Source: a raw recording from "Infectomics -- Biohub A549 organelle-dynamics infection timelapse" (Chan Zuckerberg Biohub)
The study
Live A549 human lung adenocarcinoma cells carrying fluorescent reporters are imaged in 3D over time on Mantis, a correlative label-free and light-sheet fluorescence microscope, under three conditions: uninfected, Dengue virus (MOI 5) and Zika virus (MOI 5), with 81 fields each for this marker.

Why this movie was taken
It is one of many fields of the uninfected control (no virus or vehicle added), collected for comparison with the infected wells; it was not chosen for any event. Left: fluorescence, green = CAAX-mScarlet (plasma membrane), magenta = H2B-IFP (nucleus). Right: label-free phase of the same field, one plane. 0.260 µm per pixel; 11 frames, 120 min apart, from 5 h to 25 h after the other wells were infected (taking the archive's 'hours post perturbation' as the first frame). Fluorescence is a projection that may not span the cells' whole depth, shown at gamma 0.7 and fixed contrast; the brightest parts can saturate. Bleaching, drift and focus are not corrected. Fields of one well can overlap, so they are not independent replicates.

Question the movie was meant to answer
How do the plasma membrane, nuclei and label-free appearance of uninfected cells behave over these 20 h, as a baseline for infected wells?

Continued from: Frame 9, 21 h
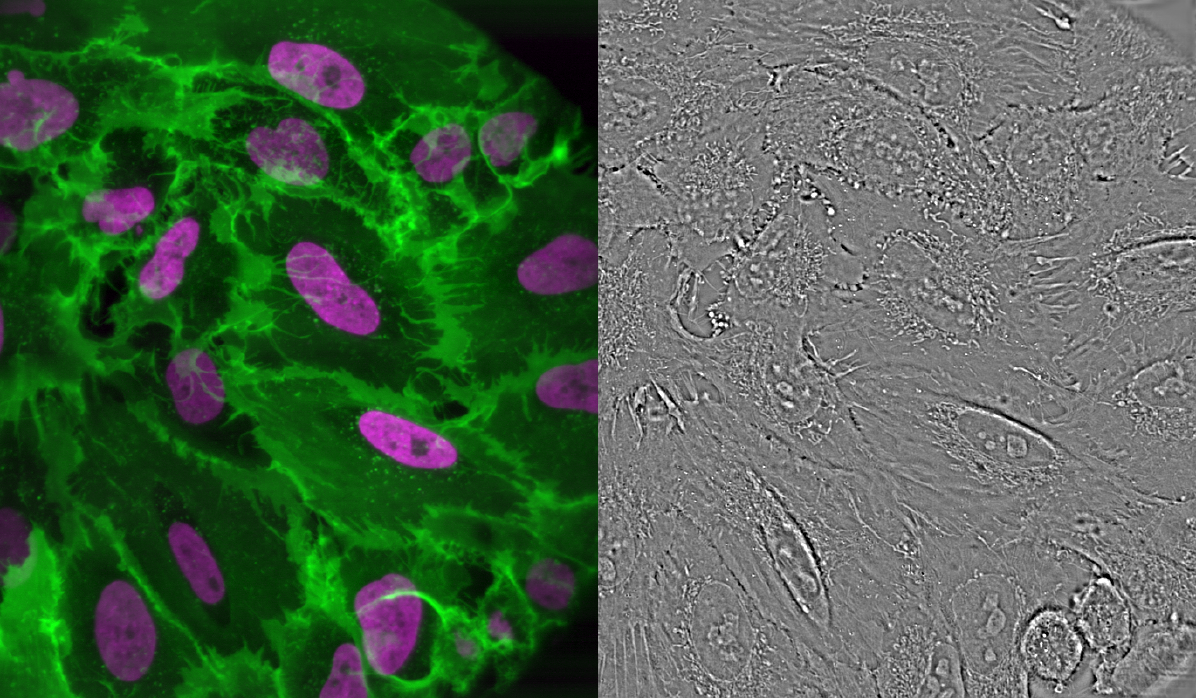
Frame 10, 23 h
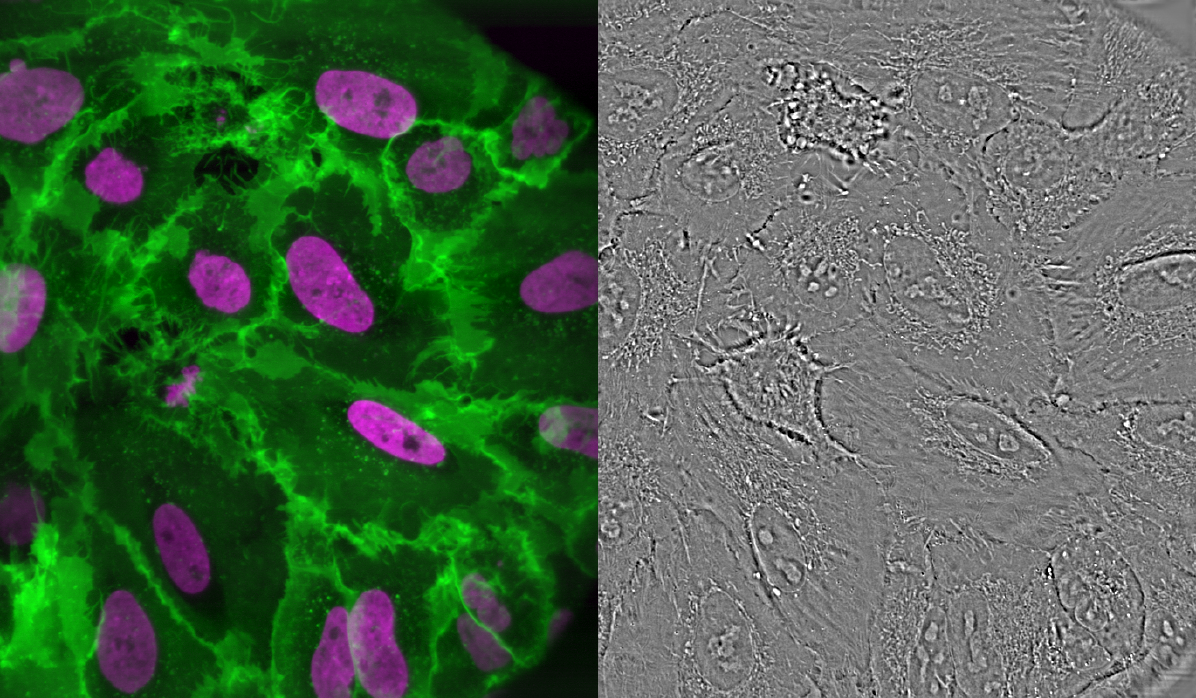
The uninfected sheet now shows mitosis directly. The cell below the left-hand pair has condensed its H2B into a small, irregular bar without a nuclear outline, fitting prometaphase or metaphase. Its body has drawn in, with phase showing a sharp, angular border still tethered by thin strands, while small holes and strand-rich membrane lie beside it.

The presumed left-hand daughters have rounder nuclei and have moved from about 18 to 39 µm apart, re-covering most of the bared substrate. At lower right, the two refractile bodies have given way to flattened cells with two weakly H2B-labelled, bilobed nuclei and a tiny separate H2B body nearby. Their summed H2B is back to at least the flat mother's level, so late division now outweighs apoptosis there, with most chromatin probably outside the projected depth at 21 h.

The heart-shaped nucleus has probably gone: nearby lies a highly refractile, blebbed mass with lacy CAAX membrane, beside bare substrate. Its only H2B is two clusters of specks about 9 µm apart. Two separate clusters, like the earlier faint bodies that were followed by flat cells, favour late division with chromosomes mostly outside the projected depth, but apoptotic blebbing remains possible. The nucleus gave no clear warning, as its chromatin at 21 h was no coarser than in earlier frames.

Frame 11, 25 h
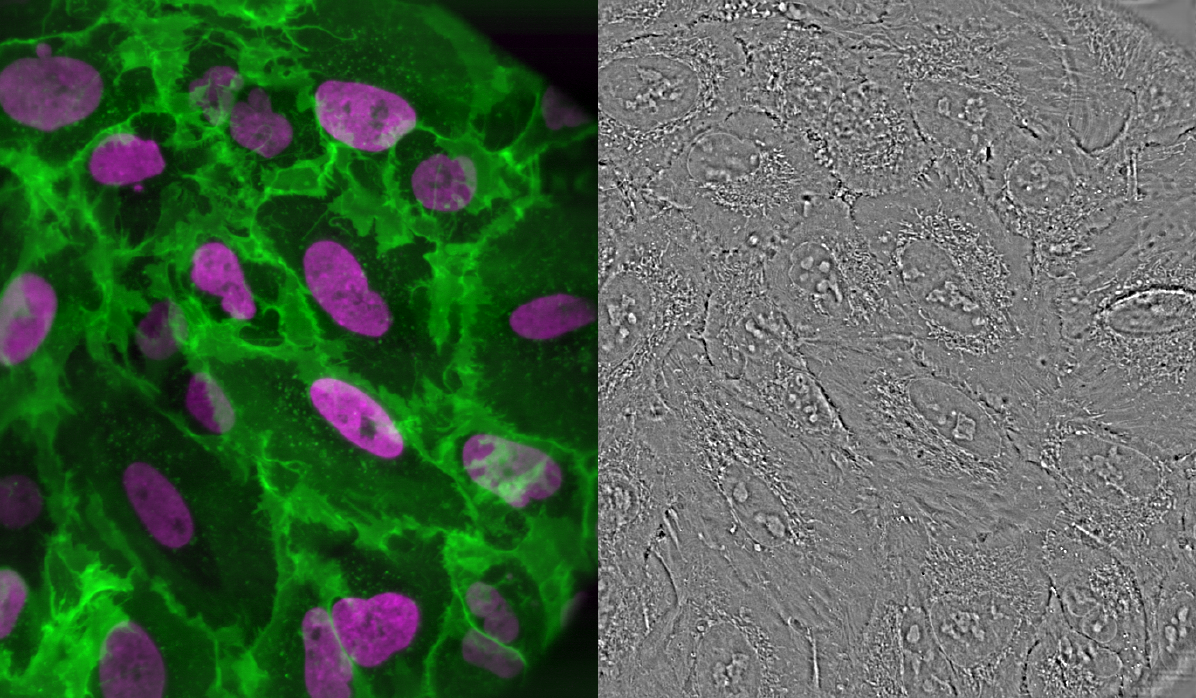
The uninfected cell below the left-hand pair has completed mitosis. Its condensed H2B bar has been replaced by two smaller, dimmer interphase nuclei about 23 µm apart, each with nucleoli in phase, so chromatin has decondensed and nuclei have re-formed within two hours. The daughters have respread, closing the neighbouring holes, and other cells' membrane partly overlies both nuclei.

At the top, the refractile, blebbed mass has given way to flat, granular cytoplasm containing two faint, lobed nuclei about 15 µm apart, together carrying roughly nine-tenths of the H2B of the heart-shaped nucleus at 21 h. Division of that cell is therefore much more likely than death, although its anaphase was not captured.

One left-hand daughter's nucleus has become constricted, and a small H2B body still lies beside the other, probably a micronucleus formed at their division. At upper left, a large interphase nucleus has kept a small H2B bud since 19 h, now on a narrow neck, so such irregularities can last for hours without virus.

The baseline is thus a sheet that repeatedly opens, reseals and divides, with no clear death in this field. In infected wells, rounding, blebbing or faint H2B in one frame should not be taken as virus-induced death.

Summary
These uninfected A549 cells maintain a mobile epithelial sheet by balancing lamellar spreading and adhesion against contraction and release. From 5 to 15 h bare substrate fell from about a quarter of the field to a few per cent, mainly by crawling and spreading, although new openings formed on the way. The cell with the heart-shaped nucleus contracted at 9 h and was flat again by 11 h. CAAX-labelled lamellae already crossed some neighbours' nuclei in the first hours and did so widely by 15 h.

Proliferation became evident later, with five probable divisions. Paired bodies beside bare substrate at 17 h were followed by two flat cells at 19 h. Another probable division produced the left-hand pair by 21 h, and the refractile lower-right pair had respread by 23 h. Below the left-hand pair, a cell with condensed H2B at 23 h was followed by two interphase nuclei at 25 h, the best-supported division. The cell with the heart-shaped nucleus probably divided too. Each pair of daughters together carried about as much H2B as the mother, or somewhat more, which favours division over death. By 25 h, the cells covered nearly all the visible substrate without clear death, probably through spreading, immigration and division together.

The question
The movie answers partly. Plasma membranes repeatedly ruffled, folded, overlapped and resealed gaps (5, 11, 15 and 25 h). Interphase nuclei moved up to about 36 µm in two hours and changed shape; some were lobed or budded without virus. Phase retained nucleoli and granular cytoplasm, while rounding cells became refractile and granular (17, 21 and 23 h), then flat cells took their place.

Thus rounding, blebbing or weak H2B in one frame does not establish viral damage. Two-hour gaps hide most mitotic stages and incomplete depth can miss chromatin. H2B dimmed by roughly a quarter to a third in most nuclei between 5 and 7 h, here and in other fields of the well, probably from bleaching or imaging settings, so it is not a reliable intensity baseline. One field cannot give division or death rates, and no infected well is shown for comparison.

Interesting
1. Nuclear irregularity may arise at division. The left-hand cell's smooth nucleus was followed at 21 h by a lobed daughter and a tiny H2B body between the pair; a similar body lay beside one daughter at 25 h, when the other was constricted. The lower-right daughters were bilobed with a separate H2B body, though their mother was already notched. Micronuclei can form at mitotic exit from lagging chromosomes or fragments (PMC6505630). Missegregation is possible; confidence is moderate. Imaging every few minutes with centromere and lamin markers would test it.

2. Lamellae override neighbours from the first hours and widely by 15 h, suggesting weak contact inhibition of locomotion. Overlap is well supported, but its cause is not. Full-depth imaging with E-cadherin and actin reporters, with Rac1 inhibited or E-cadherin raised, would test it.

3. Probable divisions cluster after 15 h here, with none recognised earlier. Two other fields of the same well show clear mitosis at 13 h, one a condensed plate and one a separating chromosome pair, so the late cluster is probably chance among few, moving cells rather than synchrony of the whole well. Confidence is moderate. Lineage tracking across independent wells with a FUCCI cell-cycle reporter would settle it and show whether infection timing must be matched to cell-cycle state.

